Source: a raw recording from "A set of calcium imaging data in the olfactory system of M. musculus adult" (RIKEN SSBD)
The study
In vivo two-photon GCaMP imaging at several stages of the adult mouse olfactory system, comparing activity during nasal airflow (natural breathing, artificial sniffing or continuous flow) and during odors at several dilutions.

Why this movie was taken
It is one trial of many, labelled increased nasal airflow; a related trial uses amyl acetate. It shows olfactory bulb glomeruli; that the signal is from mitral/tufted cell dendrites is inferred. GCaMP fluorescence rises with calcium; variant and genotype are not recorded. Artificial sniffing is inferred at one cycle per 0.6 s. Airflow rates and stimulus times are not recorded; onset near 43 s is inferred from signal timing in sampled trials of the series, and the end is unknown. Both panels show the same 509 x 24 µm strip. Top: gray fluorescence. Bottom: dF/F against the mean of 36-41 s: black no change, red +30%, yellow +80%, white +150% or more, blue -25%, cyan -50%. The movie covers 36.0 to 63.9 s of a 70 s recording, 264 frames 0.106 s apart, each averaging 3 scans. The dF/F is blurred by 4 µm, detector offset is not subtracted, and motion and bleaching are uncorrected. The trial was not chosen for its content and may be uneventful.

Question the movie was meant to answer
Does calcium signal in this strip change when nasal airflow is increased, and if so, when, where and in which direction?

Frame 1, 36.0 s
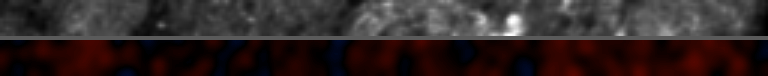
The strip crosses several olfactory bulb glomeruli, the rounded knots of neuropil where axons of sensory neurons sharing one odorant receptor contact mitral and tufted cell dendrites. GCaMP shows them as mottled patches separated by darker gaps, which probably hold periglomerular cell bodies, glia and vessels. The fine texture fits dendritic tufts, the presumed source of the signal, and the small, very bright profile beside the brightest glomerulus could be a labelled soma or thick dendrite.

In other work, sensory neurons respond to air pressure as well as odorants, so each inhalation can drive glutamate release onto the tufts and raise their calcium. Periglomerular and short-axon cells inhibit this input and the tufts, so stronger airflow could excite some glomeruli and suppress others. The trial tests which happens here, with the increase expected near 43 s.

The glomeruli are now at rest, inside the baseline window. Calcium signal sits slightly above the baseline mean, well under 30%, in most of the strip, most clearly in the glomeruli toward its two ends, while the gaps are flat or slightly below. This could be the crest of a sniff-locked fluctuation, but slow drift or bleaching would also make an early frame read high, and one frame cannot separate them.

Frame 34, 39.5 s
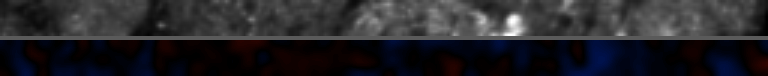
The bulb is already breathing-paced at rest: several glomeruli take part in a regular calcium rhythm of one cycle per 0.6 s, matching the presumed artificial sniff. It is largest in the neuropil beside the bright profile, which swings between about +4 to +6% and -4 to -7% with peaks near 36.7, 37.4, 37.9, 38.4 and 39.1 s. The far glomerulus beyond the dark gap and the brightest glomerulus follow at about half that size, peaking slightly earlier. Each inhalation probably drives sensory axons and so the mitral/tufted tufts; in other work such locking occurs without odor, partly through mechanosensation (PMC7378796).

The dimmer glomerulus barely joins in. The end glomerulus rises briefly near 36.4 s, while its neighbour is low, but then shows no steady rhythm, so sniff drive is unequal between glomeruli.

No glomerulus commits to a lasting rise or fall. The slightly high first frame fits the crest of a cycle. Sideways movement at this period is only a fraction of a micrometre, too small to produce most of the rhythm, though focus movement is not excluded. An airflow response must add to or change this rhythm.

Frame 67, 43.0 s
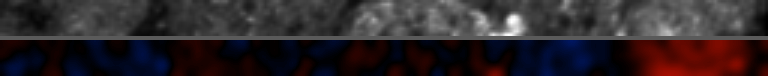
The end glomerulus starts a real calcium rise, the first in the strip. After sitting only 2-5% above baseline for parts of 41.0-41.9 s and dipping at 42.3 s, it climbs steadily from 42.7 s, averaging about +5% at 42.9 s and +10% at 43.0 s, with patches near +17%. Because the rise builds over several frames and fills nearly the whole glomerulus up to its border, it exceeds its earlier fluctuations and suggests input shared by the whole structure, probably sensory axons of one receptor type driving the tufts together. The other glomeruli have not left their usual range, which argues against tissue motion or a global brightness change. The timing fits the expected airflow increase, but a strong spontaneous transient is still possible.

The neuropil beside the bright profile keeps its 0.6 s rhythm, peaking near 42.2 and 42.7 s and in a trough at 43.0 s. Its low signal beside the rising glomerulus is therefore an ordinary phase of its own cycle, not suppression by airflow.

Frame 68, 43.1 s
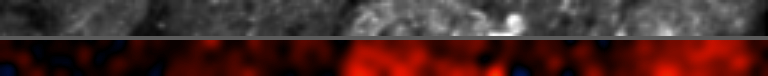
The brightest glomerulus now joins the end glomerulus in a calcium rise, about one frame (0.1 s) later. In one step it goes from baseline to roughly +20% in the half away from the bright profile and about +10% in the other half, with a sharp edge at its outer border. The end glomerulus is still climbing and averages +15 to +18%, and the dimmer glomerulus lifts slightly, by about 5%. The lag probably reflects different latencies or strengths of sensory input, as expected if inhaled air drives receptor types unequally, but one frame is too coarse to measure it.

The neuropil between the two glomeruli moves from below to slightly above baseline. Its next rhythmic upstroke was due at this moment, so the change alone does not yet show an added response. A small tissue movement or brightness change may contribute to the weak upward shift elsewhere, but the sharp glomerular borders favour local input. Whether this is a sustained airflow response or one breath remains open.

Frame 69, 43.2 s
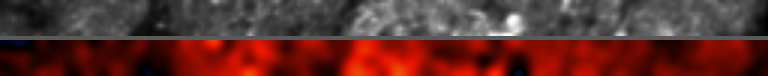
The response now spreads across the strip within about 0.2 s of the first rise. The dimmer glomerulus, which had only just lifted, climbs to about +19% on average in the part away from the brightest glomerulus and +12% in the rest, with patches near +35%, and its rise stops near the dark gap at its far border. A bright spot in its neuropil brightens in place, which argues against sideways tissue movement. The neuropil beside the bright profile jumps to about +17%, already well above any of its resting peaks, so this upstroke carries extra drive. The brightest glomerulus passes +30% in patches, while the far glomerulus beyond the gap gains only about 7%.

The end glomerulus that led is already falling, to about +10%. Its input may be brief, or feedback inhibition may be curbing its tufts; a focus shift could add to so quick a fall. The staggered order fits one inhalation reaching receptor populations with different latencies, and weakens a single global brightness change as the explanation. It does not yet show a sustained airflow response.

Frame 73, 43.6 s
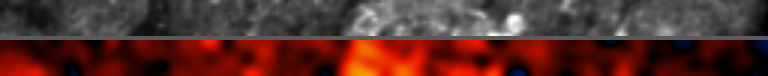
The glomeruli now diverge: the brightest one keeps gaining calcium while its neighbours pass their peaks. In the half away from the bright profile its tufts climb past +50%, most strongly at the outer border, so sensory drive there probably still outweighs local inhibition. The dimmer glomerulus peaks at 43.3-43.4 s, averaging +20 to +26%, and falls to about +12% by 43.6 s. Its peak is shorter than a sniff cycle, but it has not returned to baseline, so it resembles a strong first-inhalation burst with a slower tail.

The end glomerulus completes a single brief transient: it is back at baseline by 43.4-43.5 s, dipping slightly below in its outer half, and rises weakly again by 43.6 s. The neuropil beside the bright profile peaks near 43.3 s at about +21%, then weakens to +8%, on time with its 0.6 s rhythm but from a raised floor. The dim tissue at the far edge of the strip rises slowly to about +11%. Such different time courses argue against a global brightness change. Only the brightest glomerulus and that far edge are still building.

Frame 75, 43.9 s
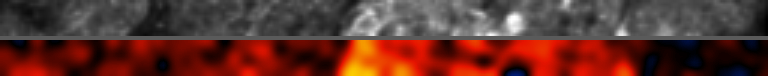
The neuropil between the bright profile and the end glomerulus fires its second enlarged pulse, one sniff period after the first. It climbs over two frames to about +21% on average, with patches near +37%, matching its 43.3 s peak, and ends sharply at the end glomerulus. Its pace is unchanged from rest; its swing is somewhat larger than at rest and rides on a raised level, so stronger sniff-locked input plus a lasting elevation probably combine here. The sharp edge suggests a separate glomerulus with its own receptor input, rather than diffuse activity or out-of-focus light.

The brightest glomerulus reaches about +70% at its outer border by 43.7 s, then levels off. Sensory drive may be meeting feedback inhibition, or the first inhalations' input may be ending. The dimmer glomerulus stays some 10-13% above baseline without a second rise. The end glomerulus falls from about +5% toward baseline in patches as its neighbour peaks. Lateral inhibition could do this, but so could its own input timing. Less than one second after the presumed onset, a sustained airflow response is still unproven.

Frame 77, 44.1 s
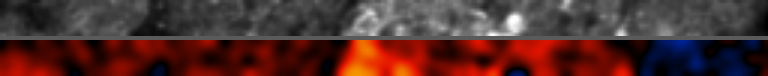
The end glomerulus drops slightly below its resting calcium just after the neuropil beside it has peaked. It averages about -3 to -4%, with patches to about -14%, mostly in the half facing that neighbour, and stops at the border between them. This trough follows its 43.4-43.5 s low by one sniff cycle, with a small peak near 43.6 s between them, so it looks like a cycle rather than steady suppression, although two troughs do not establish a rhythm. The neighbour's activity could recruit periglomerular or short-axon cells that silence the tufts, but a trough in the end glomerulus's own input would look the same.

The brightest glomerulus slips from about +70% toward +60% at its outer border, as if drive is fading and GCaMP is decaying. The neuropil beside the bright profile falls from about +20% to +13% as its second pulse ends. A persistent negative spot at that profile's edge hints at slight tissue displacement, which could contribute to the dip.

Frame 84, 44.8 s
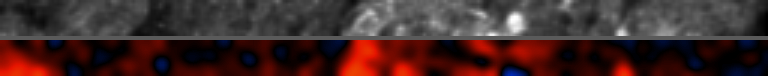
The end glomerulus now swings with the sniff, out of step with the neuropil beside the bright profile. The neuropil falls to about +7% by 44.2 s, returns to +17% at 44.5-44.6 s and falls to +4% by 44.8 s. The end glomerulus peaks at about +6% at 44.3 s, dips to -4% at 44.6-44.7 s, then returns near baseline. The neuropil already had this rhythm before the presumed airflow increase, but the end glomerulus did not show a steady one, so stronger airflow may have recruited its tufts. Its peaks come about 0.2-0.3 s before the neuropil's. Receptor populations with different latencies could explain that offset, as could lateral inhibition once the neighbour fires. The negative spot at the bright profile's edge changes at a similar rhythm, so breathing-locked tissue movement could contribute.

The brightest glomerulus fades from about +60% toward +40% at its outer border after a brief plateau, suggesting declining drive and slow calcium or GCaMP decay. The dim far edge of the strip holds its rise, averaging about +15%; because detector offset is not subtracted, the true change there is probably larger.

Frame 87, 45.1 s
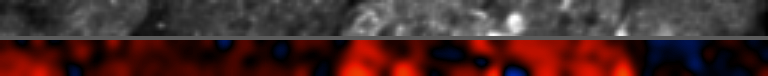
The neuropil beside the bright profile fires again, keeping to the sniff. Its calcium climbs from about +4% to +17% over three frames, across its whole width up to the end glomerulus. With the peaks near 43.3, 43.9 and 44.6 s this is the fourth enlarged pulse since the response began, each about 0.6 s after the last and on the pace it kept at rest. Repeated inhalations probably drive its sensory axons, and so the mitral/tufted tufts, now with extra input.

The end glomerulus peaks weakly near 44.9 s, then slips to baseline or just below in the half facing that neighbour by 45.1 s. A fall just after the neighbour's rise begins fits lateral inhibition, but a trough in its own input or breathing-locked movement could also explain it. The negative spot at the profile's edge persists without growing steadily as the neuropil brightens, which weakens movement as the sole cause.

The brightest glomerulus briefly holds near +40% at its outer border, so renewed input may be offsetting decay. Its dimmer neighbour is only 2-4% above baseline.

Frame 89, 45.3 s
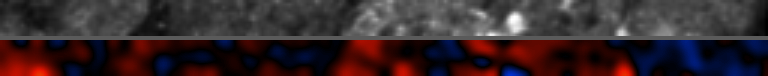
The neuropil beside the bright profile ends its fourth enlarged pulse, falling from about +17% to +5% in 0.2 s, as it has done in every cycle. Sensory drive probably lapses between inhalations, letting the tufts clear calcium. The spot at its border with the end glomerulus stays brightest, near +25%.

The end glomerulus sinks to about -3 to -5%, its dip spreading to nearly its whole width. Its trough follows the neuropil's peak by about 0.1-0.2 s, as in the previous cycles, so the two are offset by roughly a third of a cycle rather than being exact opposites. Inhibition recruited by the pulse would lag it in this way, but so would a separately timed input.

The brightest glomerulus resumes fading, to about +20% at its outer border, so its plateau was short-lived, and its dimmer neighbour is back near baseline. The negative spot at the profile's edge strengthens, keeping breathing-locked movement possible. The far edge of the strip stays raised by about 12%, which argues against a uniform brightness loss.

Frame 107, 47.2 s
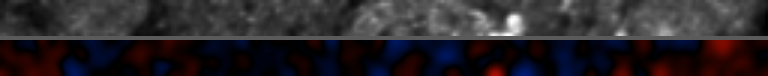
The brightest glomerulus completes its response to the presumed airflow increase, while the neuropil beside the bright profile keeps pulsing. The brightest glomerulus's outer border is still about +20% at 45.7 s and near baseline by 46.5 s with small 0.6 s ripples, so its elevation lasted roughly 3 s. The far edge of the strip also loses most of its rise by 45.9 s. Receptor adaptation or feedback inhibition could explain this decay.

The neuropil peaks near 45.7, 46.3 and 46.9 s, with peaks falling from about +14% to +10% and troughs from about +1% to -2%. The swing within each cycle, about 11-13%, changes little, so it is mainly the standing elevation that decays while sniff-locked drive continues. The end glomerulus peaks near 46.1, 46.7 and 47.4 s and dips between, at 45.8, 46.4 and 47.0 s, keeping its lead of about 0.2 s over the neuropil. Its new rhythm thus outlasts the large initial response, which fits airflow that is still raised, though lateral inhibition and separate input timing remain equally possible.

Most of the strip weakly follows the sniff, so some breathing-locked movement may add to the pulses.

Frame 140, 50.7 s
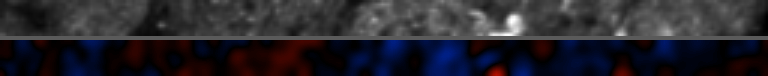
The strip settles into sniff-locked cycling close to its resting level. The neuropil beside the bright profile still pulses every 0.6 s, with peaks near 47.6, 48.1, 48.7, 49.4, 49.9 and 50.5 s. These fall slowly from about +10% to +5%, with troughs of 0 to -5%, so its swing stays near its resting size. The end glomerulus continues its own rhythm, peaking at about +4 to +7% near 47.9, 48.5, 49.0, 49.7 and 50.3 s, about 0.2 s before the neuropil, and averaging near baseline. Because this rhythm appeared with the response and persists, the raised airflow has probably not ended; the large early transients then reflect adaptation or inhibition more than stimulus loss.

The brightest glomerulus stays within a few percent of baseline, with its inner half about 2% low, and dips to -5 to -7% only in its troughs. That is too small to call suppression. The dimmer glomerulus makes a small isolated rise of about 5% near 50.4-50.5 s.

The thin extension of the bright profile disappears and reappears, so small tissue movements are clearly present, but they do not follow the cycling of the glomeruli.

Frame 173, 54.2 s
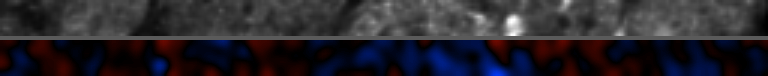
Sniff-locked cycling continues with little net change, which suggests steady sensory drive. The neuropil beside the bright profile peaks at about +5 to +7% near 51.1, 51.7, 52.3, 53.0, 53.5 and 54.1 s and falls to about -3 to -6% between, so its mean lies near baseline. The end glomerulus still leads it by about 0.2 s, peaking near 51.0, 51.5, 52.1, 52.8, 53.3 and 53.9 s at up to about +8%, with its mean drifting up by about 2% at the end. The sharp change of timing at the border between them favours two separately driven glomeruli over common movement.

The brightest glomerulus cycles weakly and averages only 2-4% below baseline, reaching -5 to -7% in its troughs. Slow bleaching, mild inhibition or slight focus drift could each account for that, so no lasting suppression is established. The dimmer glomerulus stays at baseline.

The bright profile's thin extension is lost at 53.1 s, leaving a negative spot, so small tissue or focus shifts still occur. No new airflow response is evident.

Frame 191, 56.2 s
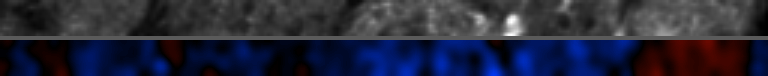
The bulb now shifts to a different state. From about 55 s, the brightest glomerulus and the neuropil beside the bright profile both sink: averaged over sniff cycles, the former goes from about -4% to -7 or -8%, and the latter from +1% to -5%, with its peaks falling from +5% at 54.7 s to about baseline at 55.9 s. The far glomerulus drops by about 3%. The end glomerulus goes the other way, still peaking near 54.5, 55.0 and 55.7 s but ending with its mean raised to about +4%, while the neuropil is at about -9%, with a sharp boundary between them.

A change concentrated within two seconds and of opposite sign in adjacent glomeruli is hard to explain by bleaching or global dimming. The airflow increase may be ending, removing tonic input from some tufts and releasing others from inhibition. In the related amyl acetate trial of the same strip, a sustained response ends at about 55-56 s, which fits a stimulus lasting about 12 s, though the times are unrecorded. Uneven focus movement remains possible. The dimmer glomerulus falls by only 1-2%.

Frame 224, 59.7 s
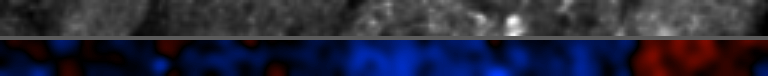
The shift becomes a lasting new state. The end glomerulus stays raised through every phase of the sniff, averaging about +7%, with the highest moments at about +12% near 57.4 s and +15% near 59.2 s and a weaker stretch at 57.9-58.4 s. Its 0.6 s rhythm is now much smaller than the standing elevation. The brightest glomerulus sinks to about -12% by 57.5 s and then stays there, lowest in the half away from the bright profile, which reaches roughly -30% at its outer border at 58.5 s. The neuropil beside the bright profile cycles between about -4% and -13%, with a swing some 30% smaller than before, while the far glomerulus's rhythm grows.

Such opposite, local changes fit a new balance of sensory drive, for instance after airflow falls: tufts that lost tonic input would sink, and others could be released from inhibition. Bleaching alone would not level off this way. A slow focus shift could contribute. The dimmer glomerulus rises 2-3% near 57 s in the half facing the brightest one and ends slightly below baseline.

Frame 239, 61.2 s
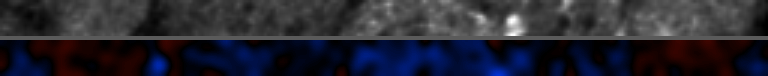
The end glomerulus's elevation declines. It averages about +10% at 59.9 s, +5 to +8% around 60.4-60.7 s and +3% by 61.2 s, so input to its tufts, or their release from inhibition, is fading.

The neuropil beside the bright profile keeps cycling at 0.6 s from below baseline: it dips to about -10 to -13% at 59.9, 60.4 and 61.0 s and returns to -2 to -4% at 60.1, 60.7 and 61.2 s. The far glomerulus beyond the dark gap shares this rhythm, dipping near 59.8, 60.4 and 61.0 s and rising a few percent above baseline between, as it did at rest. Breathing-paced sensory drive probably reaches both; small breathing-locked focus shifts could add to such weak, shared changes.

The brightest glomerulus stays low, easing from about -16% at 60.4 s in its outer half to about -8% by 61.2 s. That partial recovery argues against bleaching as the only cause and fits reduced tonic drive or slowly lifting inhibition. No new airflow response appears.

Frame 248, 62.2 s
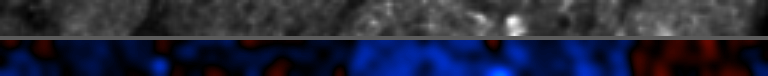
The neuropil beside the bright profile and the far glomerulus beyond the dark gap go through another shared cycle. The neuropil falls to about -9% at 61.6 s, recovers to -2% at 61.9 s and sinks again to -9% by 62.2 s, while the far glomerulus moves from -4% to +3% and back. The spacing fits breathing-paced drive to mitral/tufted tufts, riding on a lowered baseline in the neuropil.

The end glomerulus loses what remained of its elevation: it is about +2% at 61.5-61.7 s and at or slightly below baseline at 61.8-62.1 s. It then rises to about +4% at 62.2 s, as its neighbour reaches a trough. Lateral inhibition recruited by the neighbour, or separately timed input, could explain that opposite timing. Opposite signs make a uniform focus shift unlikely, though an uneven one remains possible.

The brightest glomerulus follows the rhythm weakly, easing to about -7% near 61.9 s and returning to about -13%. No new airflow response appears.

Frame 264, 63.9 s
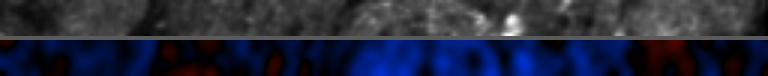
The end glomerulus now pulses in opposition to the neuropil beside the bright profile. It rises to about +8% near 62.8 s and +6% near 63.5 s, just as the neuropil is in its troughs (-10 to -13%), and falls to about baseline or +3% during the neuropil's recoveries near 62.5, 63.1 and 63.7 s. Only a central patch remains raised at 63.9 s. Its timing resembles that of the airflow period, and lateral inhibition or separately timed sensory input could each produce it. The far glomerulus cycles with the neuropil and rises above baseline at its first two peaks, so breathing-paced drive continues across the strip, though focus shifts may add to it.

The brightest glomerulus stays about 10% low, easing near 63.0 s. Across the movie, the presumed airflow increase near 43 s coincided with local rises lasting from under half a second to about 3 s and a new rhythm in the end glomerulus. A second change near 55-56 s, possibly the end of the increase, lowered some glomeruli and raised the end one.

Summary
Sensory axons sharing one receptor converge on each glomerulus and excite mitral/tufted dendrites, while local interneurons inhibit both. Inhaled air can therefore drive calcium in some glomeruli and lower it in others. Before 43 s the strip is already sniff-paced: the neuropil beside the bright profile, probably another glomerulus, swings by about 10% every 0.6 s, and the far and brightest glomeruli follow more weakly. From 42.7 s calcium rises in the end glomerulus, which peaks at 43.1 s and is back at baseline by 43.4 s. The brightest and dimmer glomeruli follow from 43.1 s. The dimmer one peaks at 43.3 s and decays over about 2 s; the brightest reaches about +70% at its outer border by 43.7 s and decays by 46.5 s. The neuropil's pulses continue on a raised floor that fades, and the end glomerulus gains its own 0.6 s rhythm, leading the neuropil by about 0.2 s until about 55 s. Around 55-56 s a second change begins: the brightest glomerulus sinks to about -12% and the neuropil to about -8%, while the end glomerulus stays raised by about 7% until 60 s, then declines. Cycling continues to the end.

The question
Yes for timing and place, but the cause is unproven. Calcium signal changes near the presumed airflow increase, and the change is local: 36.0 s shows rest, and 43.6 s shows the brightest glomerulus strongly raised while the end glomerulus is already back near baseline. Increases dominate first, within 0.3 s and in every part of the strip, with very different sizes and durations. At 45.1 s the neuropil is in a raised pulse as the end glomerulus slips toward a trough. Later the direction splits, with the brightest glomerulus low and the end one raised (56.2 s). This late change may mark the end of the airflow increase, because a sustained response in the related amyl acetate trial also ends at about 55-56 s. In other work about half of glomeruli respond to airflow, with different amplitudes (PMC13116878), which fits this unevenness. Stimulus times are unrecorded, onset was inferred from the signal, this is one trial, and focus movement is uncorrected. Bleaching alone fits poorly, because the late lowering starts within about two seconds, levels off and spares the dimmer glomerulus.

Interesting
1. The end glomerulus had no steady sniff rhythm before 43 s and a clear one from then to about 55 s, offset by about a third of a cycle from its neighbour. Stronger airflow may recruit its receptor, or lateral inhibition may carve the rhythm. The rhythm is very likely, its cause only moderately clear: strong lateral inhibition reaches a cell from only about 5% of surrounding glomeruli (PMC6367436), and mitral and tufted cells differ in sniff timing (PMC7378796). Test: step airflow with recorded sniff times and a calcium-insensitive fluorophore, then block GABA receptors locally.

2. The brightest glomerulus and the neuropil fall below rest near 55-56 s, not when their first responses decay, while the end glomerulus rises. Loss of tonic airflow drive could lower some tufts and disinhibit others. Confidence is moderate, because similar lowering occurs in the odor trial and focus may shift. Test: vary the duration of the airflow step and image glutamate release from the axons.

3. The brightest glomerulus responded unevenly, most at its outer border, which could mean distinct tuft compartments or cell types. Confidence is low, because the strip is narrow and focus may shift. Test: repeat trials with whole-glomerulus volumetric imaging and separately labelled mitral and tufted cells.

